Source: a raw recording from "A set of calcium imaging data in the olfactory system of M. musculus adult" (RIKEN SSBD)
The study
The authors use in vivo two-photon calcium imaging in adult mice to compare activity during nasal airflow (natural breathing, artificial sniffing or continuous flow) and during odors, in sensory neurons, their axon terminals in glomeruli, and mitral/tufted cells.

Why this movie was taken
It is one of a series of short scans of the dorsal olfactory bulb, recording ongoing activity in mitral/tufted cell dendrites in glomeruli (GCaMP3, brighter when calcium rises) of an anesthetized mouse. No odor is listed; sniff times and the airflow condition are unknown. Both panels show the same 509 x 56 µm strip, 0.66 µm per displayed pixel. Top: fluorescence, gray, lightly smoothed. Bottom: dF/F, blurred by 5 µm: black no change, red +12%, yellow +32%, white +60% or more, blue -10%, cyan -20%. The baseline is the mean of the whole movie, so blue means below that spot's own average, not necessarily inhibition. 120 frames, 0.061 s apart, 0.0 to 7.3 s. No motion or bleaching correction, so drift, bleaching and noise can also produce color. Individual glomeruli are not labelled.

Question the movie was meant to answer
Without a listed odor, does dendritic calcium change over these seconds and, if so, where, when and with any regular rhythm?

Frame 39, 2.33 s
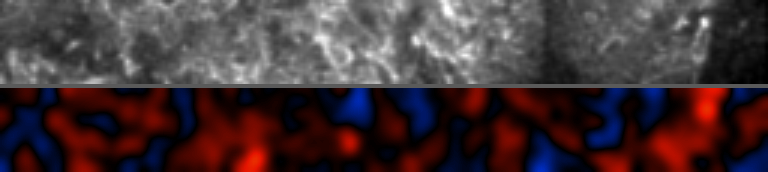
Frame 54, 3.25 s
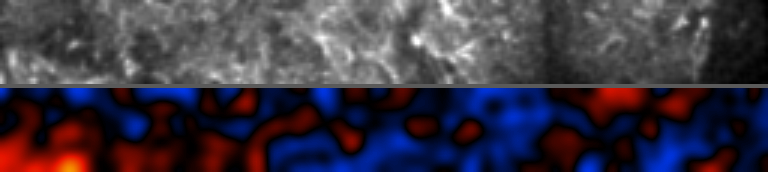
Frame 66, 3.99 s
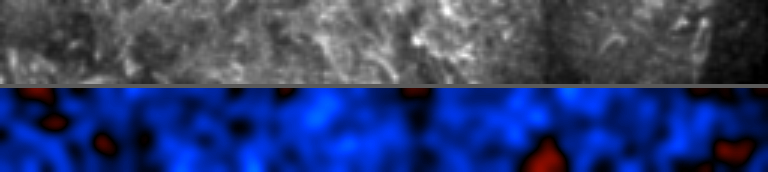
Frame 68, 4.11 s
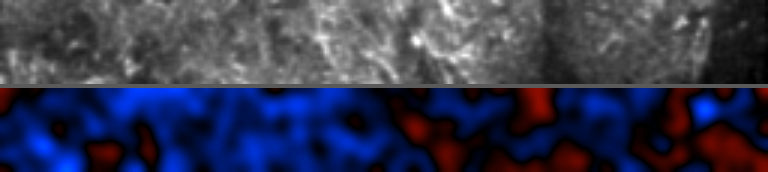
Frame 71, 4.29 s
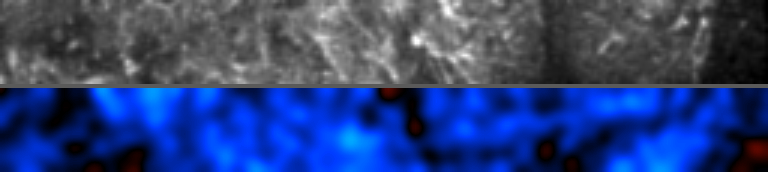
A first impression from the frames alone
A soma-sized spot inside an otherwise quiet glomerular territory has its own slow on-off-on time course. Seen: at 0.12-1.29 s this spot is the least raised place while the dendrites around it pulse. From 2.09 s it inverts: it is a raised island in every displayed frame from 2.09 to 3.31 s, even at 2.88 s when the territory is far below its mean. It is gone by 3.50 s, is among the lowest points of the territory at several times from 4.29 to 6.01 s, and is raised again from 6.56 to 7.30 s. The notes did not describe it. Persistence over more than 1 s at one place argues against pixel noise. Inference: a juxtaglomerular cell body or a single tuft could be active on its own slow schedule, possibly out of step with its glomerulus. The gray image looks more ring-like around the dark pocket in some raised frames, so a cell or dendritic loop entering focus is an equally serious explanation. Part of the early contrast is expected from a weakly responding dark pocket beside strongly responding dendrites. GCaMP3 identity of the structure is unknown.

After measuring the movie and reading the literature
One tiny structure brightens on its own schedule
In one recording from an anesthetized mouse's smell centre, a crescent about 10 µm long brightened for about 1.5 seconds, dimmed and brightened again while tissue around it kept a faster 2.8-per-second beat; slow calcium activity in one cell or dendrite is the likeliest cause, but small local movement in depth could not be ruled out.

Three decisive tests are missing and cannot be run on this file: a z-stack, a calcium-insensitive reference and a true depth-shift control. The conclusion is therefore limited to one structure in one movie, with two brightenings, the second cut off by the end.

The brightening is real. In registered gray fluorescence, a crescent about 6 by 10 µm on the right rim of a ring rises between 1.8 and 2.4 s, falls between 3.1 and 3.8 s and rises again from 6.4 s. It gains about 60% over its trough. Frame shuffling never produced anything comparable (0.63 against 3.99). The centre of the ring stays nearly flat. This could be cytoplasm around a nucleus or a curved dendrite. The first reader's early 'inversion' is not supported: the spot is simply off before 1.7 s, as it is later. The surrounding tissue is not quiet; it beats at about 2.8 Hz, which the slow signal does not show.

Focus is the serious rival. My first landmark test left out the slow spots, which favoured my reading. Repeated with only the ring left out, 0 of 107 bright landmarks changed by more than 10% in the same direction in both episodes; with a looser rule 2 of 150 did, both at one site 63 µm away. Fine texture elsewhere was equally alike in on and off epochs. Against this, 4 of 10 other slow sites peak with the ring, 5 of 10 are higher in both episodes, and a shared component holds 44% of site variance. Landmark changes in the two episodes correlate at 0.30-0.49 when slow sites are included, a small texture residue remains, sharpness dips 1-2%, and the ramps are gradual. The blur control could not detect mild defocus. I keep slow calcium in one structure at 68%, local depth movement at about 22%.

Compact slow changes occur in 3 of 3 other movies (5, 9 and 13 sites; none after shuffling). I looked at 8 of these 27, chosen as strong ones. They show that such changes are ordinary here, not what causes them.

The source paper could not be read. The nearest work opened reports spontaneous calcium fluctuations in single juxtaglomerular cells (PMC10023654); individual mitral and tufted baselines also fluctuate (PMC6597857). What is left as new is a single example of a slow event beside a beating dendritic field, perhaps shared by two sites. Cell type, calcium origin and whether the two sites are one cell are untested.

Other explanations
1. Depth change or local out-of-plane movement (about 22%). For: ring emerges from near invisibility; a partner 63 µm away moves with it; shared component in the slow sites; small sharpness dip; symmetric slow ramps. Against: 0 of 107 landmarks follow; texture test; half the other slow sites keep other times. The injected-blur control is weak: alpha 0.05-0.4 moved mean landmark change only from about -1.0% to -3.4%, so a small shift is not excluded.
2. Astrocyte or other non-neuronal calcium (about 5%): fits the slow shape; the record calls the indicator M/T but gives no expression strategy.
3. Lateral drift (about 2%): shifts at most 0.25 px global, 0.35 px local, not tracking the ring.
4. Noise (under 1%): shuffle null. Bleaching or whole-movie baseline (under 1%): the raw signal rises again at 6.5 s.
5. Low contrast of a dark pocket beside pulsing dendrites explains the first reader's early 'least raised' impression, not the later rises (about 2%).
Sub-question, same cell or two co-driven structures: ring-partner r=0.92 exceeds the maximum-over-10-sites phase-randomised null (95th percentile 0.79; 0 of 3,000), but local movement would give it as well, and their fast residuals share little (r=0.12).

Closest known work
Nearest opened: PMC10023654 (passages): spontaneous calcium fluctuations in single adult-born juxtaglomerular cells, 57.5% of control cells, maintained under odor deprivation. Same: endogenous single-cell calcium changes in this layer. Differs: awake, Twitch-2B, 12-day-old adult-born cells, no comparison with the host glomerulus beat. Left as new: only one example of a slow event beside a beating M/T dendritic field.
PMC6597857 (opened, passages): baseline activity of single M/T cells can fluctuate during a trial; GCaMP6f, artificial inhalation; no slow event inside one glomerulus described in the passages read.
PMC3578271 (opened, passages): anesthetized; about 90% of odor-responsive juxtaglomerular neurons fire without odor; 12 of 13 respiration-locked; no spontaneous neuropil transients except with deep breaths. Differs: this slow event shows no beat peak.
PMC13116878 (opened, passages): awake, basal activity similar among elements of one glomerulus and reduced by anesthesia. One independently timed element would be an exception, if neuronal.
PMC3610170 and PMC4219419 (opened, passages): odor-response imaging; nothing on this in the passages read.
PMC7244196 and PMC5890244 (not opened, search abstracts only): infra-slow accessory-bulb mitral firing; diverse odor timing of sister M/T cells.

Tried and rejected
First blockwise texture test, r=0.33 outside the spots, shared frames between training and test; with separate windows 0.08, or 0.07 without the left-edge structure (spatial-shift null SD 0.033, maximum 0.076): about two SD, a small residue that leans towards focus and is not explained away. Landmark test excluding slow spots judged partly circular and redone. Antiphase with the glomerulus rejected: early and trough contrast equal. Beat-locking of the excess: raw rim versus neuropil fast correlation 0.71 early, 0.59 on, 0.51 off, no 2.8 Hz peak in the ratio; bleed-through from neuropil fits. My earlier wording that other spots simply peak at different times was too strong: 4 of 10 peak with the ring. Script failed once. Astrocyte search refused, no searches left.
Could processing have made it? The blurred dF/F panel and whole-movie mean did not: the rise is in the gray panel itself without them. Ratio to surround did not create it: the raw rim rises too. Display smoothing and gamma (undone here) may change the size of the percentages, not the timing.

